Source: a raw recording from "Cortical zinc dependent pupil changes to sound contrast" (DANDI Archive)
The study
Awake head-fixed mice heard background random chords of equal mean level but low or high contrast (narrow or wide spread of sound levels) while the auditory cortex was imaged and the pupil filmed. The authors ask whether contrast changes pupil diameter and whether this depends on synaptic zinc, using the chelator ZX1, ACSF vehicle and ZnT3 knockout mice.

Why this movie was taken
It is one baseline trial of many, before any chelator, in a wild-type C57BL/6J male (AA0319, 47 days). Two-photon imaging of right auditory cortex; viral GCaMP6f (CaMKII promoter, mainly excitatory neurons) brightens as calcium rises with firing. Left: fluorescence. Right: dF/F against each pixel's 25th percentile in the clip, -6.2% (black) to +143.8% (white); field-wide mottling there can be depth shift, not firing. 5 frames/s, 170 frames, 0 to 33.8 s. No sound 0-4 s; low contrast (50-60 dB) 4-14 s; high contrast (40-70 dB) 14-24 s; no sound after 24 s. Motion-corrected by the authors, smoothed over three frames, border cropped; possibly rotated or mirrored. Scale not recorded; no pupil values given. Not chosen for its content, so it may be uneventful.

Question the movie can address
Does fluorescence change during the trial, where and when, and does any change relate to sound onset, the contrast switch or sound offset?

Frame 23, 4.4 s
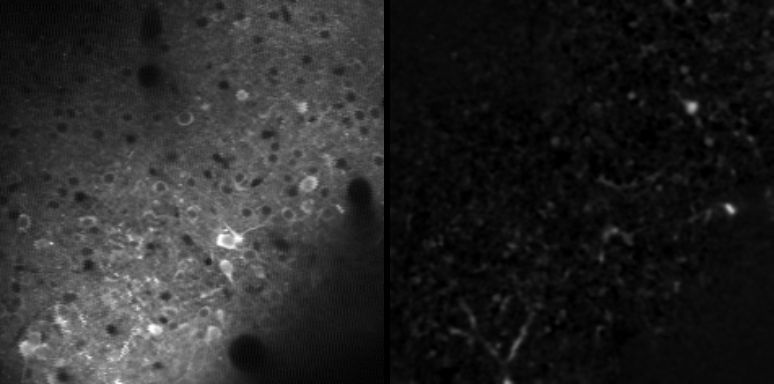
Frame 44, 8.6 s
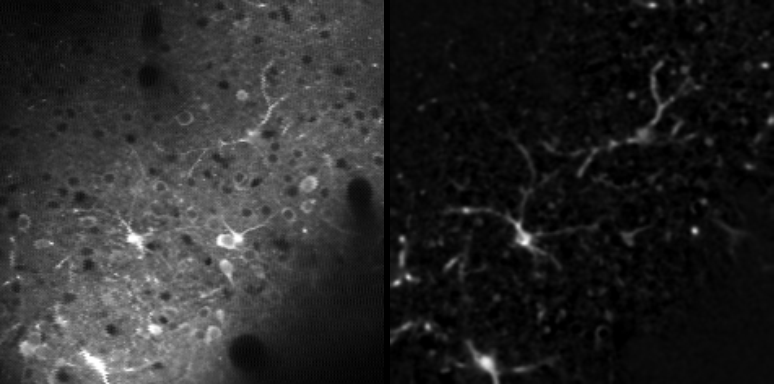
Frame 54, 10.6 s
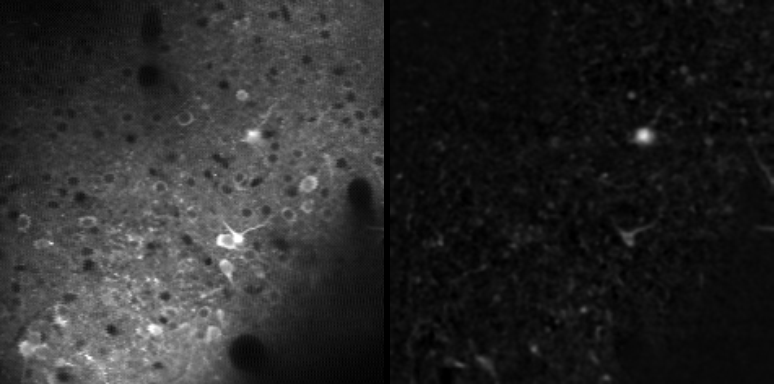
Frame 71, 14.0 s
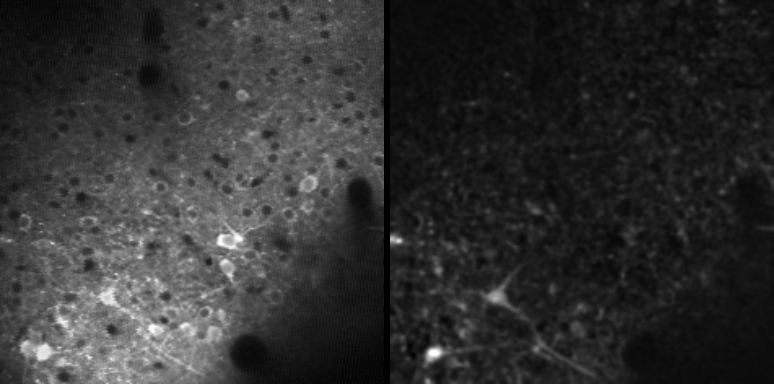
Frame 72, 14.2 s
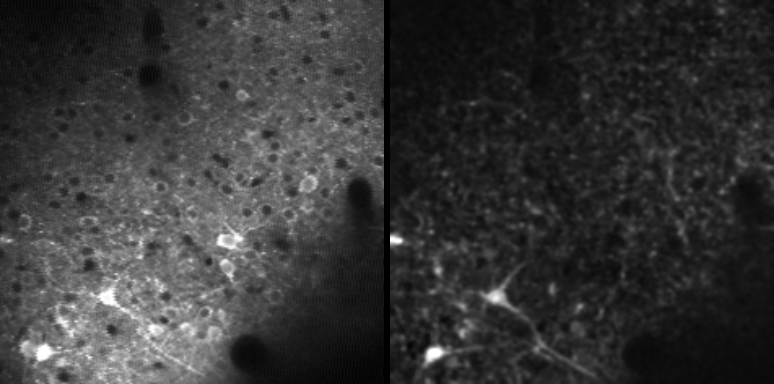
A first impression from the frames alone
A compact cell is seen active only in silence, as a sound-suppressed neuron would be. Seen: the cell rises at 1.0 s and holds strongly from 2.0 to 3.6 s. It is still bright at 3.8 s, fading at 4.4 s and a trace at 4.8 s. I find no clear rise in the sampled sound frames after that. It returns at 24.2 s, is at the top of the scale by 24.6-24.8 s and stays there to 27.0 s, with further rises at 28.4 and 31.2 s. All its noted rises fall in the roughly 40% of the clip without chords. My earlier notes used the pre-sound burst as evidence against an offset response. Taken together, the two periods could instead mark a cell held down by sound and released at offset. Inference: sound-driven inhibition or a tonic silence preference. Against this, the first burst may have begun to decay before the chords started, the cell was picked after the fact, and this is one trial.

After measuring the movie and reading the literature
One neuron seen firing only in silence
In one trial, a neuron in mouse auditory cortex lit up before the sound and again just as 20 seconds of sound ended, but its first burst died away before the sound began, so a response to the sound ending, or chance, fits better than a neuron silenced by sound.

One cell, in one trial, is the finding. The decisive test, the same cell over many trials with movement and pupil recorded, cannot be run from these files.

The observation stands. A compact soma gives a small transient at 1.0 s and a large one from 2.0 s, shows no event of its own through the chords, and rises again within 0.4 s of sound offset, holding for about 3 s. The ring stays at or below 10% while the cell reaches 172%. Smoothing, 25th-percentile scaling and clipping of up to 17% of its pixels could blur timing by one frame and flatten peaks, but could not create the bursts or the gap. Whole-frame shift was zero by a test that detects half a pixel; local and depth shifts are untested.

Suppression by sound is not shown. The first burst's estimated drive reached zero by 3.8 s, before the chords. Decay was about 0.9 s across sound onset and again after the second burst, in silence, with a faster tail at 5.0-5.8 s when the signal was small. At the end of the clip the cell is as quiet in silence as during sound. One measurement favours suppression: 10 of 22 units here have events only in silence, against 5.5 expected (p=0.02). That excess is absent in the other five movies (16 of 54 against 13.6, p=0.20).

An offset-linked burst is better supported. The pattern was found here, so I tested it elsewhere: 10 of 54 units in five other animals start an event at offset, against 3.3 expected (p=0.003), half of them in rec_16124261. Three of 54, in two animals, show the exact profile (0.19 expected), two of them weak. Against it, only 3 of 22 units in this movie start at offset, which is not unusual (p about 0.2), one other movie has none, and being active in both silences is not enriched elsewhere (4 of 54 against 2.6). Arousal at offset is not separable: field-wide fluorescence climbs before offset here, and rec_16124261 has a large pupil dilation.

Offset responses, and neurons suppressed by sound, are established in auditory cortex; the nearest opened paper is PMC13725235, with PMC2214813 and PMC8673837. Only the 20 s chord stimulus is new. The source paper was not found in the open collection, so whether it plots such cells is unknown.

I infer a spontaneous burst followed by an offset-linked burst at about 60%, coincidence at 25%, and true suppression with release at 15%.

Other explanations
1. Sound-suppressed neuron released at offset (about 15%). For: 4 of 170 circular shifts of this cell's train leave sound event-free (2.4%). In this movie 10 of 22 units have events only in silence against 5.5 expected (common-shift p=0.02, independent p=0.021), which favours this reading here. Similar profiles occur in two other animals. Against: that silent-only excess is absent in the other five movies (16 of 54 against 13.6, p=0.20). The first burst stopped before sound. There is no dip below baseline, which GCaMP in a silent cell could not show anyway. The cell is equally quiet at 32.8-33.8 s in silence.
2. Chance (about 25%). For: 3 of 22 units here are active in both silences against 0.84 expected (p=0.06; 0.04-0.27 by threshold), not decisive; 8 of 22 are sound-only (9.0 expected). Against: with release required, 1 of 22 against 0.05 (p=0.05, the lowest reachable for a cell chosen for this pattern).
3. Movement or arousal at offset (inside the 60%). For: global and ring signals rise from about 22 s, neighbours rise before offset; rec_16124261, the movie with the clearest offset units, has a large ongoing pupil dilation. Against: the target itself rises only from 24 s. No pupil data for this trial.
4. Depth shift or neuropil (under 3%). Ring at most 10% and falling while the cell reaches 172%.
5. Tonic preference for silence (under 5%, counted inside rival 1). It decays to baseline in continued silence.

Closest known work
Nearest: PMC13725235 (opened at passages): awake mouse auditory cortex, two-photon; offset responses, some reported with sustained inhibition, though inhibition before offset was detected only in electrophysiology. Differs: 500 ms sounds, GCaMP6s, 15 repeats.
PMC2214813 (opened at passages): unanesthetized rat auditory cortex; neurons suppressed by tones, off responses and mixtures; fewer neurons decrease than the roughly 10% that increase. Differs: cell-attached, 100 ms tones, repeated trials.
PMC8673837 (opened at passages): mouse AAF offset responses grow with sound duration and occur to white noise. Differs: electrophysiology, short sounds.
PMC6230796 (opened at passages): mouse contrast gain control; the passages read do not treat offset of the background.
PMC13326863 (opened at passages): some auditory cortex neurons follow spontaneous whisking; supports the arousal rival.
PMC6610078 (abstract only): AAF has stronger offset responses than A1.
Left as new: only the stimulus, 20 s of random chords switching contrast, in one trial per animal.

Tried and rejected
The first onset detector did not list the target among cells active in both silences, so it failed its positive control and was discarded; the deconvolution version recovers it. Counts in a check were rejected as main evidence because several ROIs are pieces of one cell (15 offset starters fell to 3 of 22 units after merging); a check uses merged units, three thresholds and a common shift per movie that keeps cell-to-cell correlation. Pooling all six movies gives offset starters 13 of 76 (4.7 expected, p=0.002) and the exact profile 4 of 76 (0.24 expected); the version without the main movie is preferred because the pattern was found in the main movie. Tests are not corrected for multiple comparisons. Soma 134,209 in the knockout was rejected as a repeat (111% at 15.6 s during chords). Local patch tracking failed on a software error and was not rerun.

